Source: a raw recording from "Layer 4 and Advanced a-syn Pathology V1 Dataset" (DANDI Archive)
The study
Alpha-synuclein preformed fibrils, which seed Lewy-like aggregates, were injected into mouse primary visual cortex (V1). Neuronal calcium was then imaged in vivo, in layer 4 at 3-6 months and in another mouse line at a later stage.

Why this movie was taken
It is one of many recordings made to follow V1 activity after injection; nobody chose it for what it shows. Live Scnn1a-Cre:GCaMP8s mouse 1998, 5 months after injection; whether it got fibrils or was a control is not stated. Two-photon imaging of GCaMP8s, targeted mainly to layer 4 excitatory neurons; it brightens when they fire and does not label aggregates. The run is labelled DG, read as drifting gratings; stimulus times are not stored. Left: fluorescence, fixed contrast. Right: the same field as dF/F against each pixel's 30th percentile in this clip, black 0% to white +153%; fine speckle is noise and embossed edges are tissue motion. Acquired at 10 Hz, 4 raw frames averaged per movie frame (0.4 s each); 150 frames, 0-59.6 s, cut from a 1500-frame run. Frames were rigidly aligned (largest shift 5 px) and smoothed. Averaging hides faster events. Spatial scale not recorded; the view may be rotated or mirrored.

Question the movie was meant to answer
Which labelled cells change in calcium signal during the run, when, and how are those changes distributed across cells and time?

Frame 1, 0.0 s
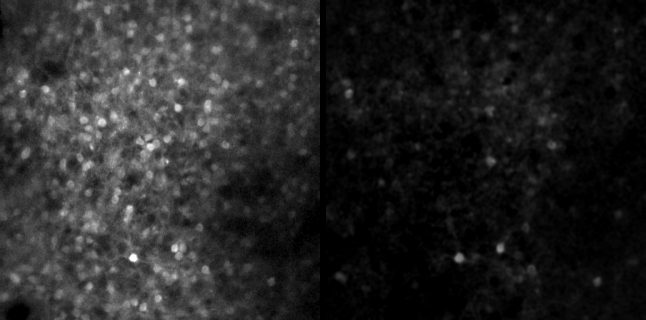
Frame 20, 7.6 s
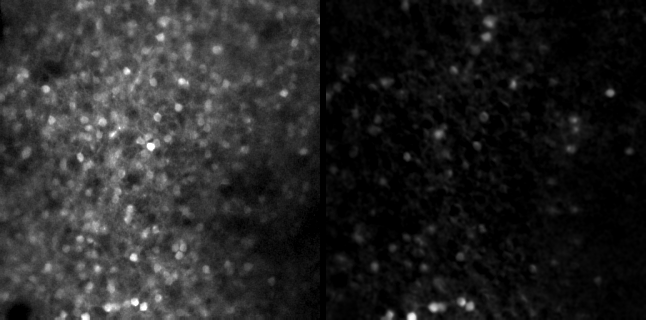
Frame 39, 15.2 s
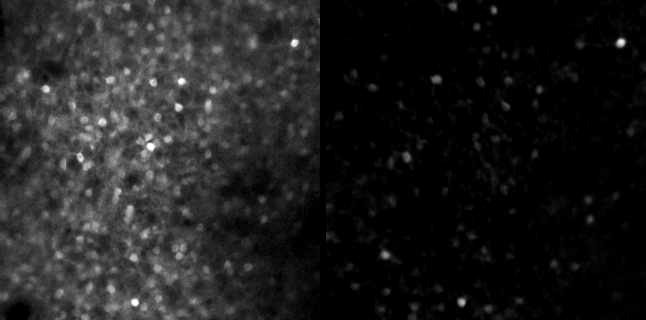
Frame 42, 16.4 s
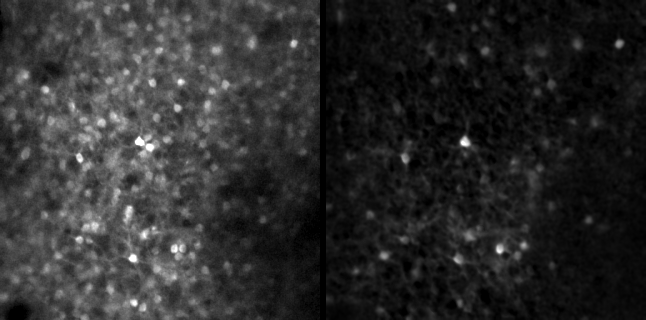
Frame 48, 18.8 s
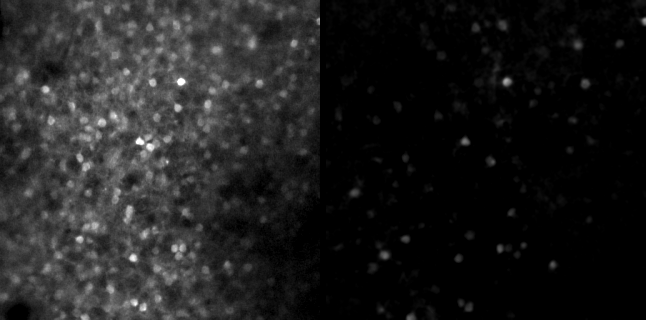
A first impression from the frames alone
The long-firing neuron was already in the plane and weakly active before the movement, then changed its mode of activity. The notes call this cell new at 38.0 s and allow that it moved into focus. At the same place relative to the central cluster, the close-ups show a weakly raised soma at 0.0 s and again at 18.4-18.8 s, with only brief, modest signal. From 38.0 to about 47.6 s it is near display saturation through volleys and lulls, it lapses by 48.8 s, and it is moderately raised again at 50.0 and 59.6 s. A cell visible earlier that is bright while the focus shifts, then lapses and returns in a steadier plane, is hard to explain by focus alone. Inference: one excitatory cell switched from sparse to sustained firing when the mouse probably moved, through arousal or locomotor gain, a persistent preferred stimulus, or a cell-specific rise in excitability. Plateau-like calcium handling without matching spikes is also possible. Fibril effects cannot be addressed.

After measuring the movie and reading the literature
A pre-existing neuron's ten-second bout after movement
One visual-cortex neuron that had already flickered weakly at the edge of focus became strongly bright for about ten seconds just after the tissue moved, then went back to short events; it was very probably not a new cell, and weaker but equally long bouts appear in other recordings, including ones with steady focus.

What cannot be tested comes first. The clip has one movement and one bout, with no running, pupil or stimulus record, no depth stack and no electrical recording. Cause, spiking and exact focus therefore remain open.

The reader asked whether the bright neuron beside the central cluster was new at 38 s. Very probably it was not. In three early events, at 0, 18.8 and 30.4 s, the same place shows a dim oval with a bright spot on one edge, perhaps the start of a dendrite. The same outline returns later. Two of three later footprints match the early one better than all 285 other cells do; the third, at 58.8 s, only equals the typical match, and a fourth early bump did not match.

The tissue blurs at 35.6 s, and a different plane is in focus at 36.4-37.6 s. The soma is then cut more fully: its body-to-spot ratio rises from about 0.6 to 1.1 and is back near 0.6 by 50 s. So part of the contrast before and after is optical. The main event is harder to blame on focus. Between 37.6 and 38.0 s the cell doubled, the largest step of 286 cells; the next largest was 1.52-fold. Between 47.2 and 48.8 s it lost a third, the largest fall of 286, while the image structure was as steady as usual. Against this, the tissue was changing again at 38.0 s, mostly in a direction unlike the first shift, and the trace follows estimated displacement after 38 s. The fall is thus stronger evidence than the rise. The top is clipped, so height and any plateau shape are unreadable.

A lasting change of mode is not supported. The cell ranked first of 286 during the bout but fourteenth afterwards, when separate events resumed, somewhat larger than before and in an imperfectly recovered plane.

Long bouts are ordinary in these mice. In 5 of 5 other movies, 40 of 1,469 cells stayed raised for ten seconds, though none as strongly. Three of those movies, with 19 such cells, kept steady structure; in the other two movement is not excluded. One cell in the same mouse stayed up for 22 s.

The nearest paper opened reports locomotion responses of layer 4 excitatory cells in V1, and modulation is known to differ between cells. Axial motion is a known confound. What remains new is one strong example with a weak prior history. The field brightened after the movement, which weakly suggests a change of state but may include the plane shift.

Commitment: one pre-existing neuron, a real transient calcium bout enlarged by focus, about 75% likely. Arousal or stimulus drive is inference; a fibril effect is untestable here. No source paper was found.

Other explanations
1) Focus alone (about 8%): for, renewed structural change at 38 s, Spearman 0.77 with displacement; against, step and fall both rank 1 of 286 and the fall has no matching structural change.
2) A different cell entering the plane (about 7%): for, the soma outline changes at 36.4-37.6 s (map correlation 0.73) and the 58.8 s footprint only equals the null median; against, same edge spot in 3 early and later events, 2 of 3 later footprints above all 285 nulls.
3) Lasting switch in excitability or firing mode (about 7%): for, later events larger (+304, +237 against +187, +173) and whole clip after 48 s somewhat raised; against, rank falls from 1 to 14 of 286, events are discrete again, plane not fully recovered.
4) Calcium plateau without matching spikes (about 3%): not excluded without electrophysiology; the flat top is largely clipping, and the trace dips at 44.4 s.
5) Cause of a real bout, arousal/locomotion against preferred stimulus: undecided. Field mean 185.8 before, 218.3 during, 211.1 after, and 71% of 286 ROIs slightly up (median only +0.04 dF/F), which weakly favours a state change but may include the plane shift.
6) Fibril effect: not testable.

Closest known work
Nearest: PMC5030095 (passages opened): locomotion responses of V1 excitatory neurons during gratings or darkness, including 331 layer 4 excitatory cells not differing from layer 2/3. Same area, layer and cell class; differs in having running speed and GCaMP6f. Left over here: one strong bout with a known weak prior history, cause unknown.
PMC5289925 (passages opened): cell-specific, stable locomotion modulation in V1 (correlations -0.30 to 0.81). Same idea of distinct single-cell gain; no bout of this kind in the passages read.
PMC7318612 (passages opened): axial motion during locomotion changes apparent fluorescence; somata said to change relatively little over a few micrometres. Same confound, applied to synapses.
PMC8643497 (passages opened): PFF-seeded mice show higher transient frequency and amplitude in S1 at rest and whisking. Other area, striatal injection, known treatment.
PMC9481246 (abstract opening only): behavioural variability contributes to apparent representational drift.

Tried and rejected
Claiming the plane simply moved back at 38 s: rejected, 80% of the change is off-axis.
Saying all other movies lack movement: narrowed to 3 of 5 with stable structure.
Stimulus locking: field-mean power is broad at 1.8-3.1 s, no clean period.
Same cell in mouse 1998's other movies: template matches 0.22-0.25, no better than unrelated mice (0.25-0.26).
Flat top as plateau: rejected because of clipping.
2.8-3.6 s bump as identity evidence: rejected, 0.56.
Processing: 4-frame averaging cannot create a 10-s bout but hides fast bursts and blurs movement; rigid alignment leaves plane and warp changes; 8-bit clipping flattens the top; the 60-s excerpt of a 150-s run hides earlier and later history and other movements; the right panel's percentile baseline was not used for the traces. ROIs are automatic peaks, and the displacement index comes from image structure that activity can contaminate.

